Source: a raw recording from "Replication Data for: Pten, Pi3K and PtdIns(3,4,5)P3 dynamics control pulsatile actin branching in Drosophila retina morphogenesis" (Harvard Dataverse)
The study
The authors filmed live Drosophila retinas (pupal, inferred; exact age not recorded), comparing wild-type eyes with pten, Pi3K21B and Rac1 Rac2 mutants, Rac1 overexpression and Pi3K-CAAX clones, using reporters of junctions, F-actin, myosin II, PIP3 and its regulators.

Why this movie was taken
It is one of several recordings of mosaic eyes in which Act-FLP-out GAL4 clones express constitutively active Pi3K catalytic subunit (Pi3K-CAAX); Pi3K makes PIP3. Green: tGPH, a GFP-tagged PH domain that senses PIP3. Magenta: UAS-RFP, marking the clones (inferred from genotype). Overlap is white. Ommatidia are seen face-on; in general each has four cone cells inside two primary pigment cells, surrounded by lattice cells and bristles. Single panel, 68 frames about 60 s apart, 0 to 67 min; 0.133 µm per pixel before downscaling. No stimulus is recorded. The images were z-aligned, smoothed and projected, then three projections, apparently of different depths, were combined by pixelwise maximum, so depth is lost. Contrast is fixed. The eye is curved and the slab thin, so dark edges, changes in visible area or fading may reflect focus drift or bleaching; sudden whole-field jumps are probably movement.

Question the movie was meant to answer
How is the PIP3 sensor distributed inside and outside the Pi3K-CAAX clones, and does its level or pattern change over time?

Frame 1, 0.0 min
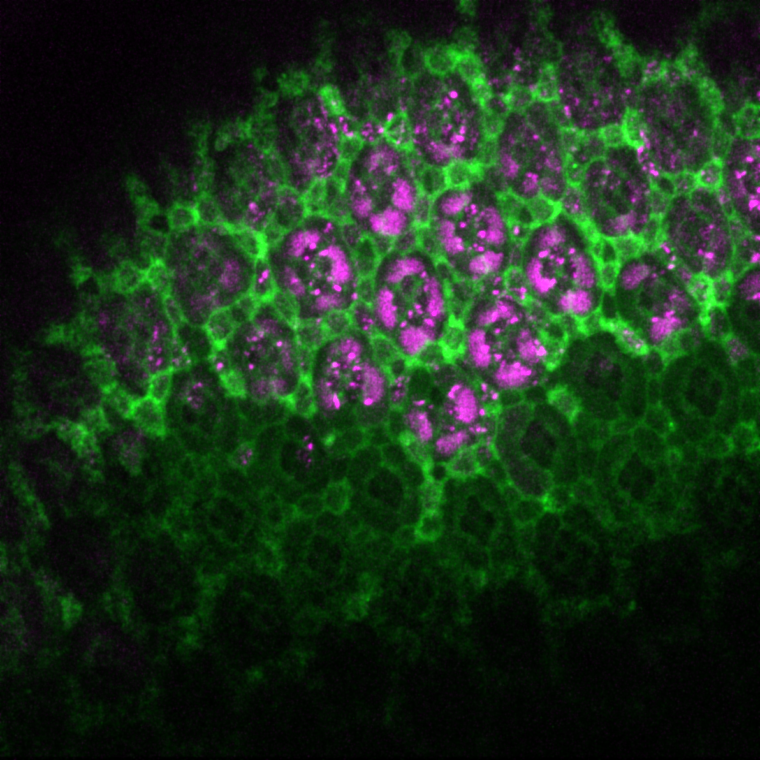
This is a Drosophila retinal epithelium in which each ommatidium's cone cells and primary pigment cells sit within a shared lattice of pigment cells and bristles. Lattice cells shape the eye by remodelling their contacts, and in other work those contacts shorten and lengthen in cycles as myosin II pulls and branched actin pushes back. Pi3K converts PIP2 to PIP3 at the plasma membrane, Pten reverses this, and PIP3 can recruit activators of Rac and so promote actin assembly. The CAAX tail anchors Pi3K to the membrane, so clone cells should make PIP3 constantly. The experiment asks whether that changes where PIP3 sits and whether it still fluctuates.

The clone already appears to be in a high-PIP3 state. Within the RFP-marked territory, tGPH is strong along lattice cell outlines and also fills many of their profiles, whereas ommatidia just outside show thin, faint outlines. This drop between adjacent ommatidia argues for a clonal effect, although the far dim region may simply lie out of focus. RFP fills lobes that are probably cone cells, plus puncta that may be vesicles. These lobes carry less tGPH than the lattice, yet about 1.4 times as much as the pigment cell interiors of an unmarked ommatidium at the border. Cone cells may therefore respond less than lattice cells, or the sensor may lie at another depth.

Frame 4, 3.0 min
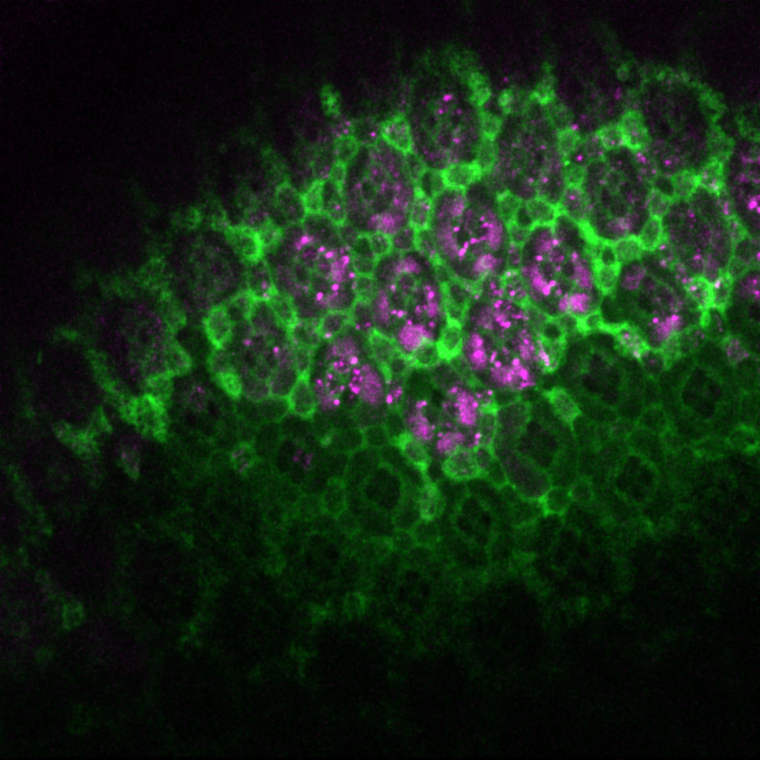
The clone keeps its high-PIP3 state over these three minutes. Lattice cells in RFP-marked territory remain strongly outlined by tGPH, while ommatidia just across the boundary stay dim, so the difference between neighbours persists, as expected if membrane-anchored Pi3K outpaces Pten. No lattice cell shows a clear rise or fall in PIP3 that stands apart from its neighbours.

In several clone ommatidia, the RFP lobes progressively fade while thin tGPH outlines, probably cone cell contacts, become visible between them. Cone cells are unlikely to lose this much RFP so quickly; a shift of the curved eye through the imaged slab fits better, since the outermost ommatidia also fade from view. This weakens the earlier idea that cone cells respond less: their membranes do carry some tGPH, and the lobes may be cell bodies or nuclei lying at another depth. The RFP puncta change arrangement, consistent with moving vesicles, though the focal shift could also bring different ones into view.

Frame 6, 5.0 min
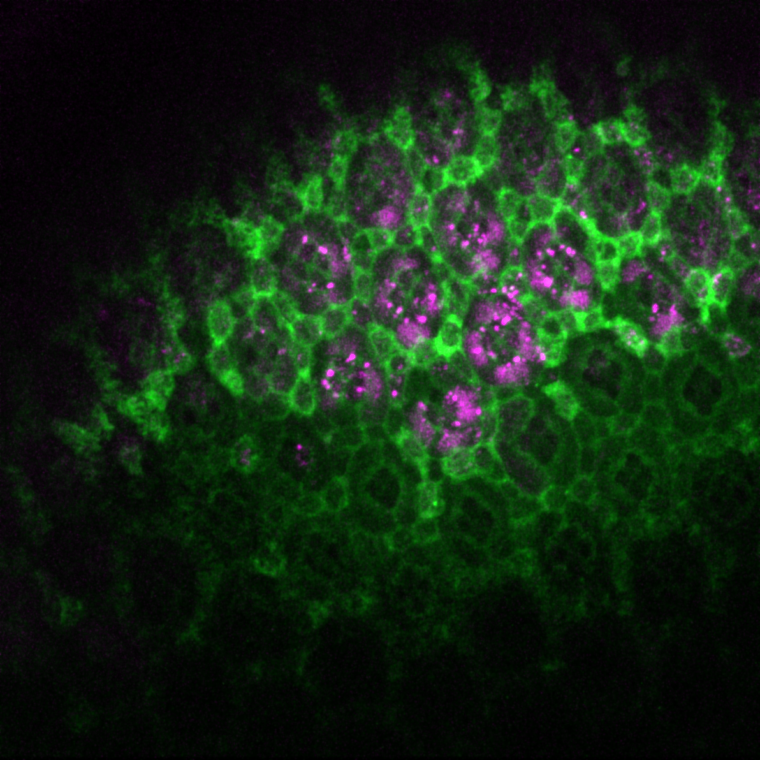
The clone keeps its high-PIP3 state, and the difference looks cell-autonomous. Along the border, strongly outlined lattice cells directly touch an ommatidium whose outlines are thin yet sharp, so focus alone cannot explain that step. Isolated bright lattice or bristle cells also stand among dim neighbours, as expected if PIP3 stays in the membrane of the cell that makes it; some carry RFP, but others show too little to call them clonal.

In the dim ommatidia, the cells ringing the dark cone cell centre, probably primary pigment cells, hold diffuse tGPH, consistent with sensor left in the cytosol when PIP3 is scarce. In the clone, the RFP lobes form a broken ring around each centre, where cone cell bodies could bulge beneath the primary pigment cells.

A few thick lattice outlines soften into rounder profiles as peripheral ommatidia blur, which suggests focal drift rather than PIP3 pulses. RFP puncta rearrange again.

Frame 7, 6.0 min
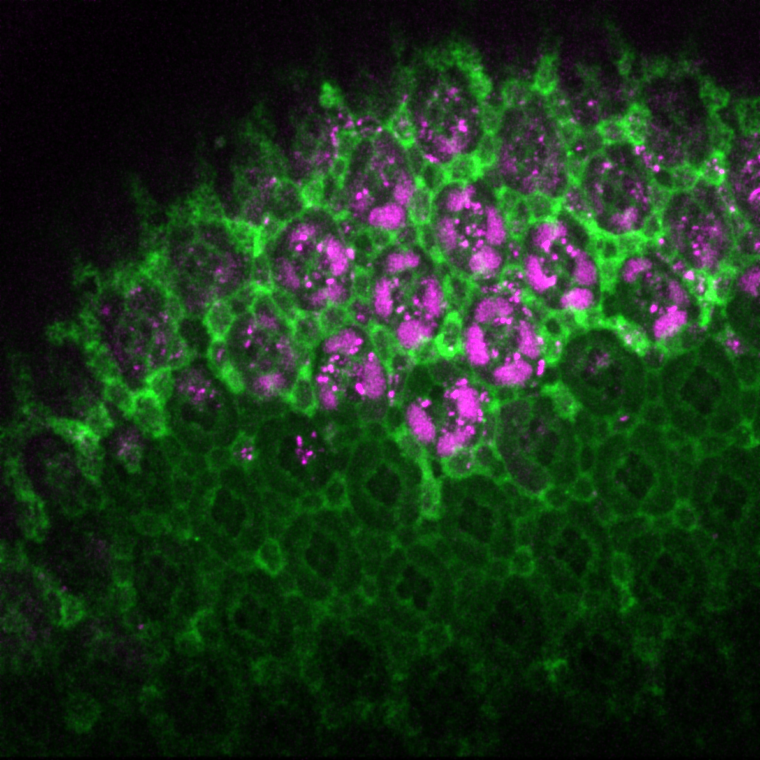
The clone still holds high PIP3, and the low-PIP3 state beyond it is now better supported. More ommatidia outside the clone have come into view, and they keep thin lattice outlines, diffuse tGPH in probable primary pigment cells and dark centres. Their dimness nearby therefore is not just lost focus, although the farthest ones remain blurred. A few small cells among them have brighter rims without obvious RFP; these could be bristle cells with naturally higher PIP3, or weakly marked clone cells.

RFP lobes return within one minute across many clone ommatidia, while peripheral ommatidia reappear. New RFP synthesis would not be so fast or synchronous, so the imaged slab has probably moved back through the same cells. Several ommatidia show four separate lobes, as expected of four cone cells and too many for the two primary pigment cells. Lattice tGPH looks somewhat different in places, but a PIP3 change cannot be separated from this shift.

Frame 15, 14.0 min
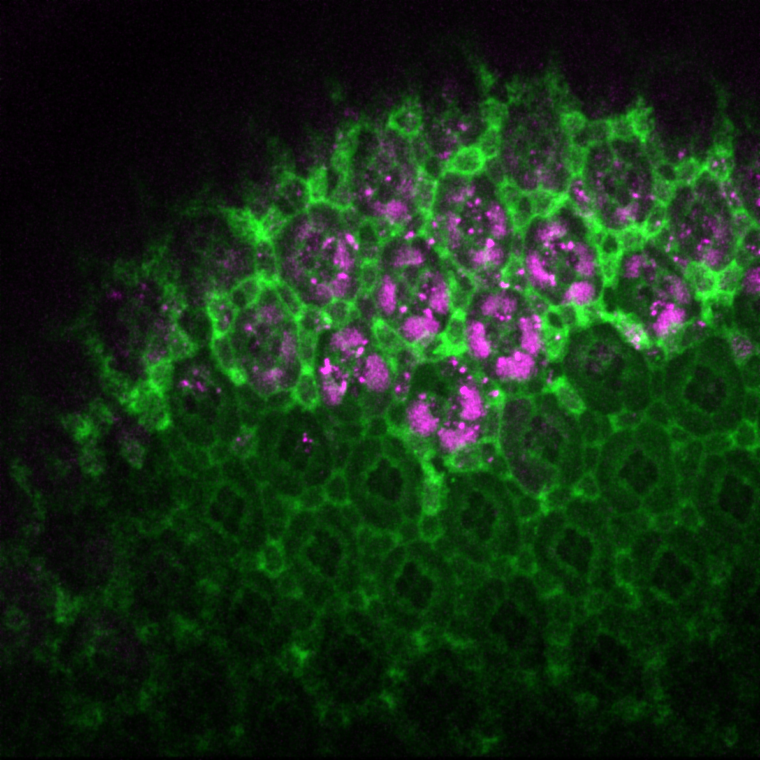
The Pi3K clone still holds high PIP3 after eight more minutes, with no pulse shared across its cells and no spread into neighbours. The spur of bright lattice cells projecting beyond the border stays bright, and the ommatidia touching it stay thinly outlined, as expected if each cell's own Pi3K and Pten balance sets its PIP3.

One border ommatidium sharpens this: a crescent-shaped cell, probably one of its two primary pigment cells, carries faint RFP and a brighter tGPH edge than its surroundings, while its interior does not stand out. This suggests primary pigment cells also respond, although part of that edge is shared with strongly marked neighbours.

A small lattice or bristle cell high in the clone keeps strong tGPH, and its closed rim becomes easier to trace as its profile opens. Its overall signal does not rise, so this is probably a change of apical section or shape rather than a PIP3 gain. The RFP lobes around it fade gradually while the outermost ommatidia recede and four-lobed cone cell centres sharpen outside the clone, which fits slow focal drift. RFP puncta keep rearranging between minutes, probably as vesicles move.

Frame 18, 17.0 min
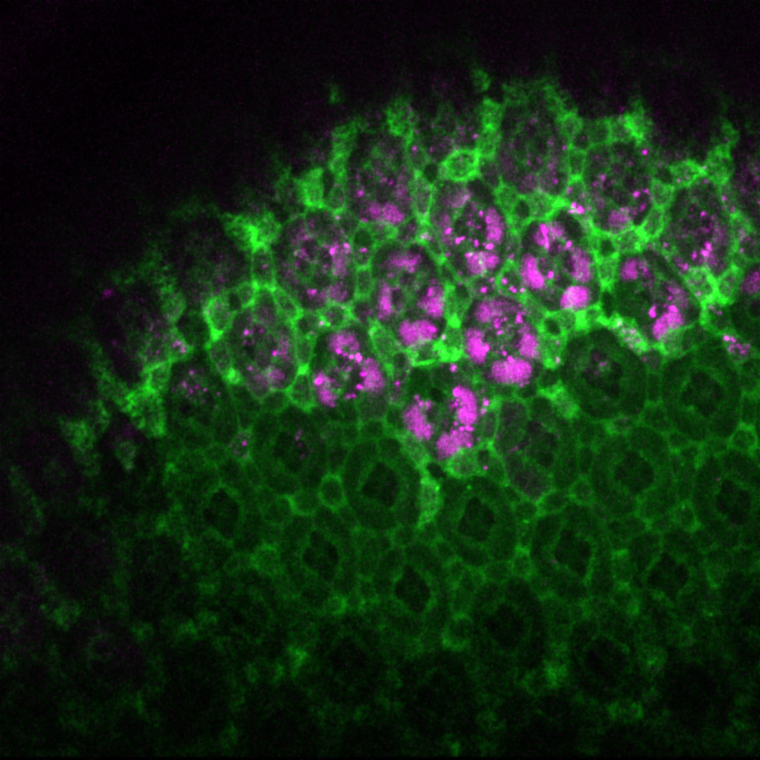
The Pi3K clone keeps its high-PIP3 state, with no pulse or spread over these three minutes. The small cell high in the clone still has its closed tGPH rim, so its PIP3 looks sustained rather than like a brief burst. Another small cell near the outer edge changes from an outlined to a blurrier, filled profile as nearby ommatidia recede, which probably reflects focus.

The lowest strongly marked ommatidium is informative. It keeps three large RFP lobes and a dark gap in the fourth position throughout, as expected if the clone border runs through its cone cell quartet and leaves one cell unmarked. This strengthens the reading of the lobes as individual cone cells, although the fourth could lie at another depth.

RFP puncta rearrange every minute while the lobes stay put, consistent with vesicles moving inside cells whose positions are stable. The lattice shows no clear neighbour exchange.

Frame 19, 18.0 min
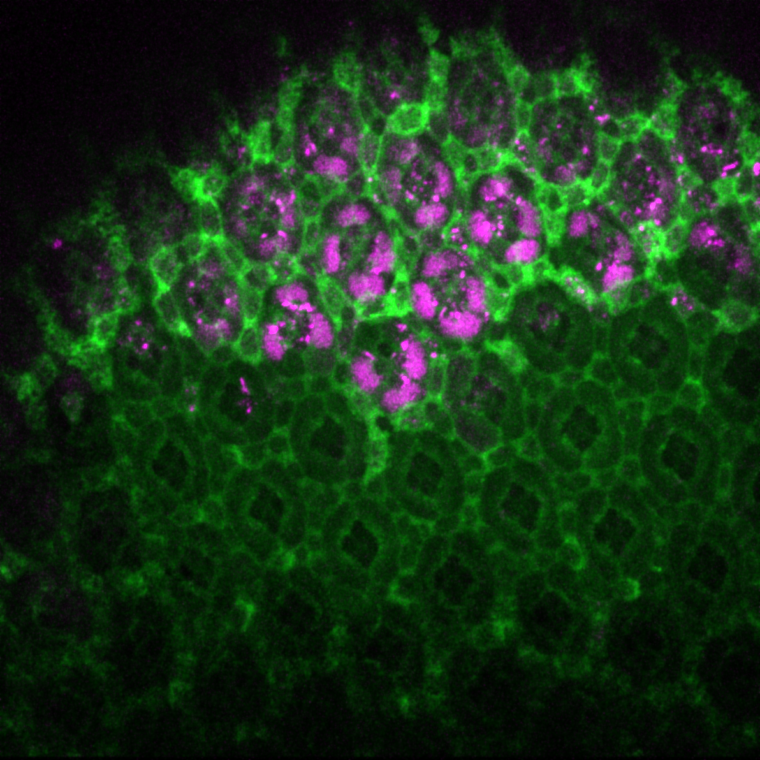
The Pi3K clone keeps its high-PIP3 state while the whole retina is displaced by about two-thirds of the spacing between ommatidia. Clone and surrounding cells move together, keep their neighbours and show no obvious stretching, so this is whole-tissue movement or repositioning, not lattice remodelling. The tGPH pattern travels with the cells, including the small closed-rimmed cell and the bright spur, which argues against uneven illumination producing the difference at the clone border.

The shift brings more of a border ommatidium into view, with RFP in some cells and a dim, unmarked sector. Its clone-side neighbour likewise has marked lobes beside an unmarked cell with weak, diffuse tGPH. Both fit a clone border dividing individual ommatidia and support cell-by-cell control of PIP3.

In one mostly low-PIP3 ommatidium, faint central RFP puncta become a bright short streak. That is too fast for new synthesis; vesicles have probably clustered or entered the imaged slab, with no matching tGPH rise.

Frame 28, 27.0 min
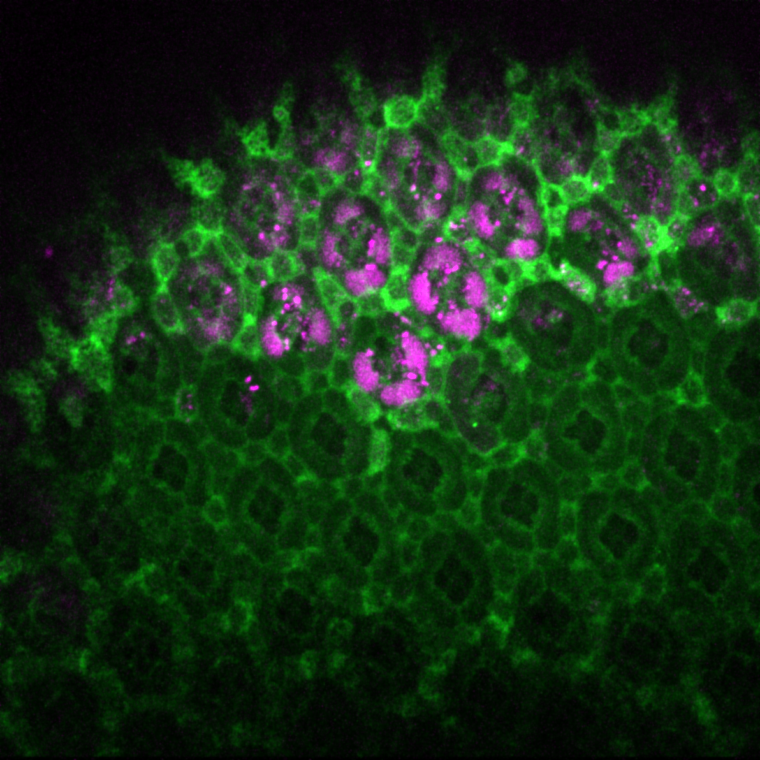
The Pi3K clone holds its high-PIP3 state for nine more minutes without a shared pulse, while PIP3-rich membrane inside one border lattice cell may be redistributing. This cell, which touches a low-PIP3 ommatidium, starts out filled with grainy tGPH, already more than twice the level of the unmarked lattice. By about 22 min part of that signal gathers into a bright arc along its outward-facing tip, and a bright edge remains to the end. Its overall tGPH rises by only about 6%, and the bright band is matched by a dimmer one beside it. A moving edge or a reshaped apex therefore fits better than a PIP3 gain, and a small change in depth remains possible, since the outermost ommatidia recede again.

The lowest strongly marked ommatidium keeps its unmarked quarter while its other lobes shift in outline, supporting a clone border through the cone cell quartet. Across the border, the RFP streak breaks into separate puncta, favouring clustered vesicles over a stable structure, again without a tGPH rise. Lattice cells show no clear neighbour exchange.

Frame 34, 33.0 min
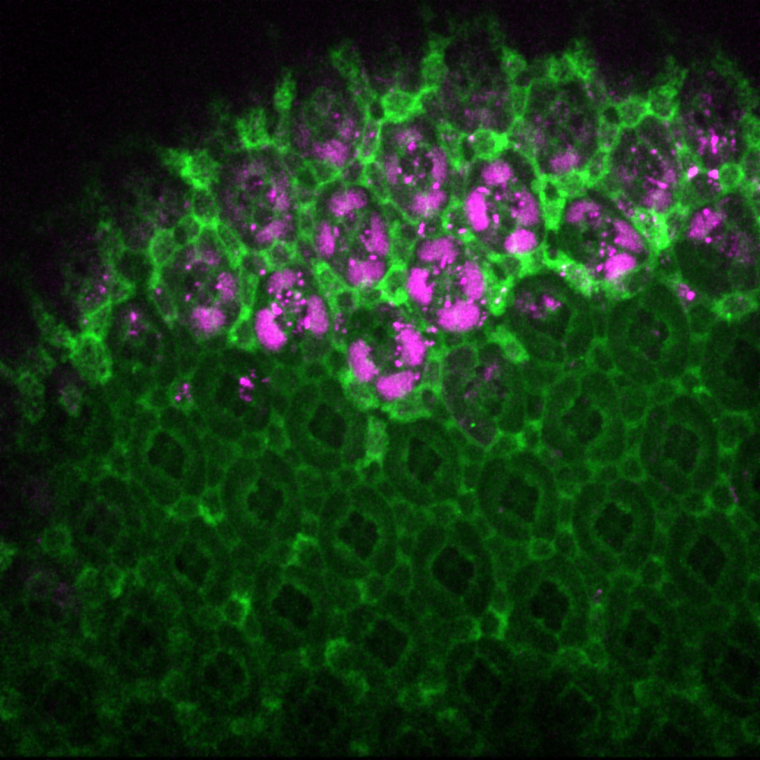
The Pi3K clone keeps its high-PIP3 state for six more minutes, with no shared pulse and no spread across its border. More low-PIP3 ommatidia far from the clone come into view with thin outlines and dark cone cell centres, while the clone's outer ommatidia regain RFP. Both probably reflect a shift in imaged depth, and the newly visible ommatidia extend the unmarked comparison without showing a PIP3 change.

That shift resolves the clone's cone cells better. Several ommatidia now show four compact RFP lobes around a centre of moving puncta, while the border ommatidium shows three and its empty quarter, strengthening the mosaic-quartet reading.

The small closed-rimmed cell high in the clone holds a round tGPH outline through about 31 min, then looks flatter and more filled. It stays bright, so its PIP3 has not clearly fallen; either its outline is being remodelled or another depth is being sampled. Across the border, the RFP puncta gather into a compact spot and separate again, consistent with mobile vesicles.

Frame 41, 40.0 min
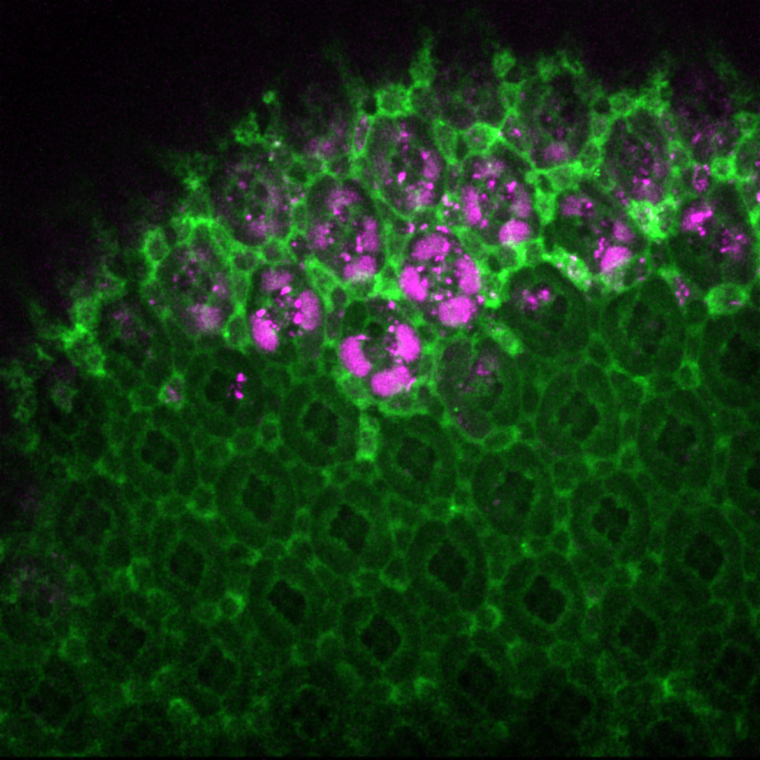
The Pi3K clone holds its high-PIP3 state for seven more minutes, while single cells in the low-PIP3 lattice beyond it change PIP3 locally. One small unmarked cell has a bright tGPH edge at 33 min, loses about 40% of that signal by 36 to 38 min and begins to regain it at 40 min. Elsewhere a contact between unmarked lattice cells brightens steadily and stands out by 39 to 40 min. The outlines around both stay sharp and change much less, so focus explains these events poorly. They are probably local PIP3 pulses that Pten then clears, and constant Pi3K could mask such pulses in the clone. Changing depth may still cause some other patches to weaken or appear, since cone cell centres far from the clone sharpen as its outer ommatidia recede.

The small closed-rimmed cell high in the clone regains its open, outlined profile by 34 min and keeps it, so its flattening in my last note was probably a passing change of depth rather than remodelling. The bright spur beyond the border and the mosaic quartet's unmarked quarter also persist.

Across the border, the RFP puncta stretch into a streak, separate, then gather again with no tGPH rise, as expected of vesicles clustering reversibly.

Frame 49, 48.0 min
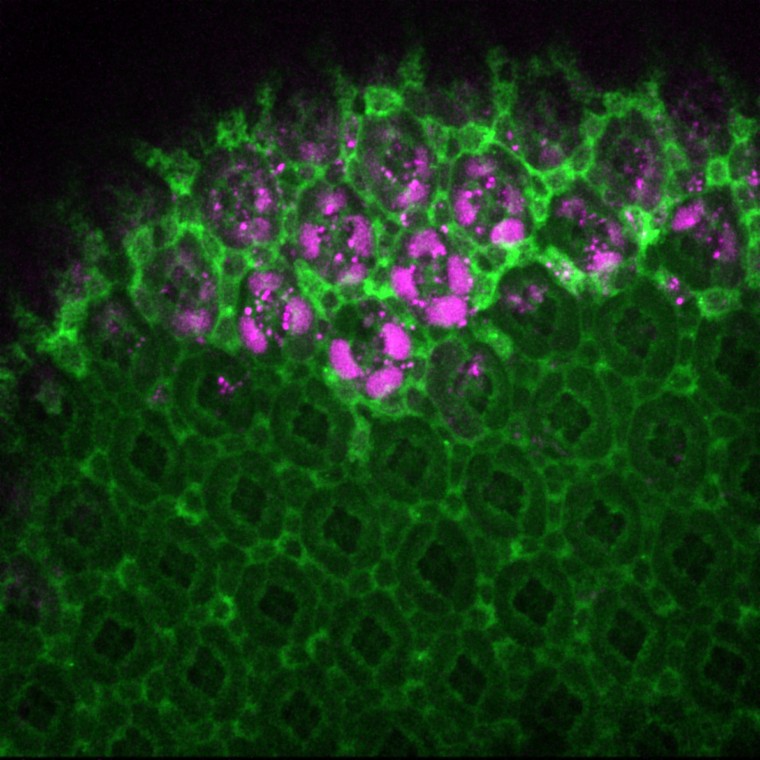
The Pi3K clone holds its high-PIP3 state without a shared pulse, but one small structure inside it behaves differently. Between two clone ommatidia, a tiny round profile that has sat against the same lattice cell since about 30 min starts as a tGPH ring, becomes a compact, bright spot by 44 to 45 min, then fades to a faint ring by 47 min and is hard to find at 48 min. Adjacent lattice membranes stay steadily bright, so a focal shift alone fits less well. It could be a large membrane vesicle closing and losing PIP3; in Dictyostelium, macropinosomes close from PIP3-rich cups within about a minute (PMC7616836), much faster than this. A small cell, perhaps of a bristle group, narrowing its profile is also possible, and its identity is unclear.

In the unmarked lattice, the small cell whose edge dimmed and recovered peaks again near 44 min and weakens by 46 min, while the bright contact elsewhere fades by 42 min. This supports brief, local PIP3 pulses there.

The spur beyond the border is dimmer and thinner at 48 min, so its brightness is less constant than I described. Its PIP3 may be falling, but cone cell centres far from the clone also sharpen, pointing to a change in depth. The mosaic quartet keeps its unmarked quarter, and lattice cells show no clear neighbour exchange.

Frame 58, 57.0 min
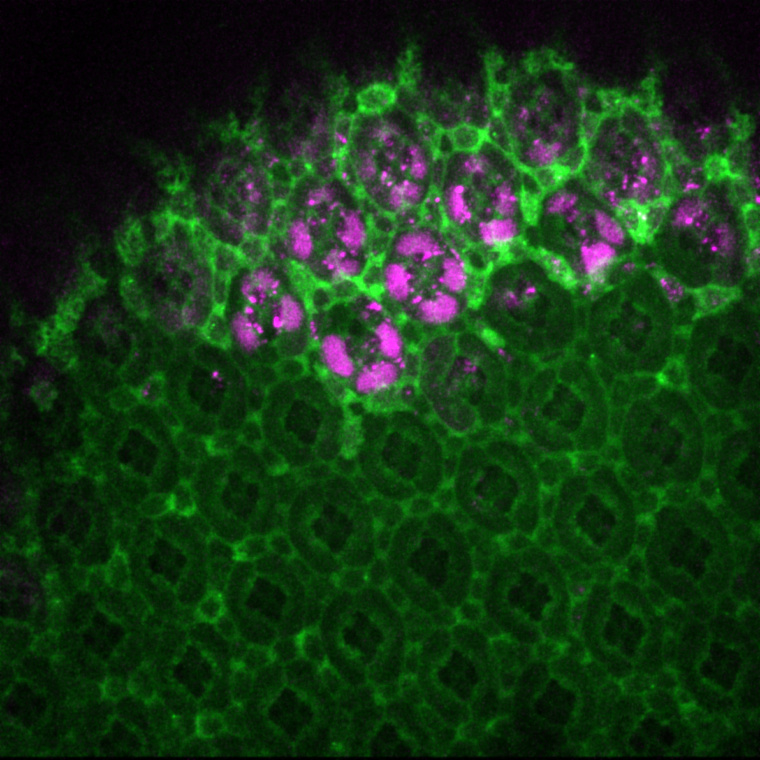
The clone keeps its high-PIP3 state for nine more minutes, with no shared pulse or spread, while single lattice cells inside it change profile. High in the clone, one lattice cell goes from a bright, filled patch to an open tGPH ring by 54 min and stays that way. A second opens at 56 min but looks filled again at 57 min. Their membranes stay bright throughout, so these cells are probably changing apical shape or being cut at another depth, not losing PIP3. Some ommatidia recede at one flank while another sharpens at the top, which suggests the eye is tilting.

The spur does not regain its earlier strength; it stays about a tenth dimmer than at 40 min, though still far brighter than the unmarked lattice. At the border, a bright, filled lattice cell shortens by roughly a quarter without dimming, possibly narrowing its apex.

In the unmarked lattice, the small cell with the pulsing edge dims by 53 min and brightens again by 57 min. Its edge has now brightened and faded more than once, which favours a local PIP3 cycle over a single change of depth.

The RFP-marked crescent cell keeps a distinct tGPH rim, consistent with a PIP3 response in primary pigment cells. Lattice cells show no clear neighbour exchange.

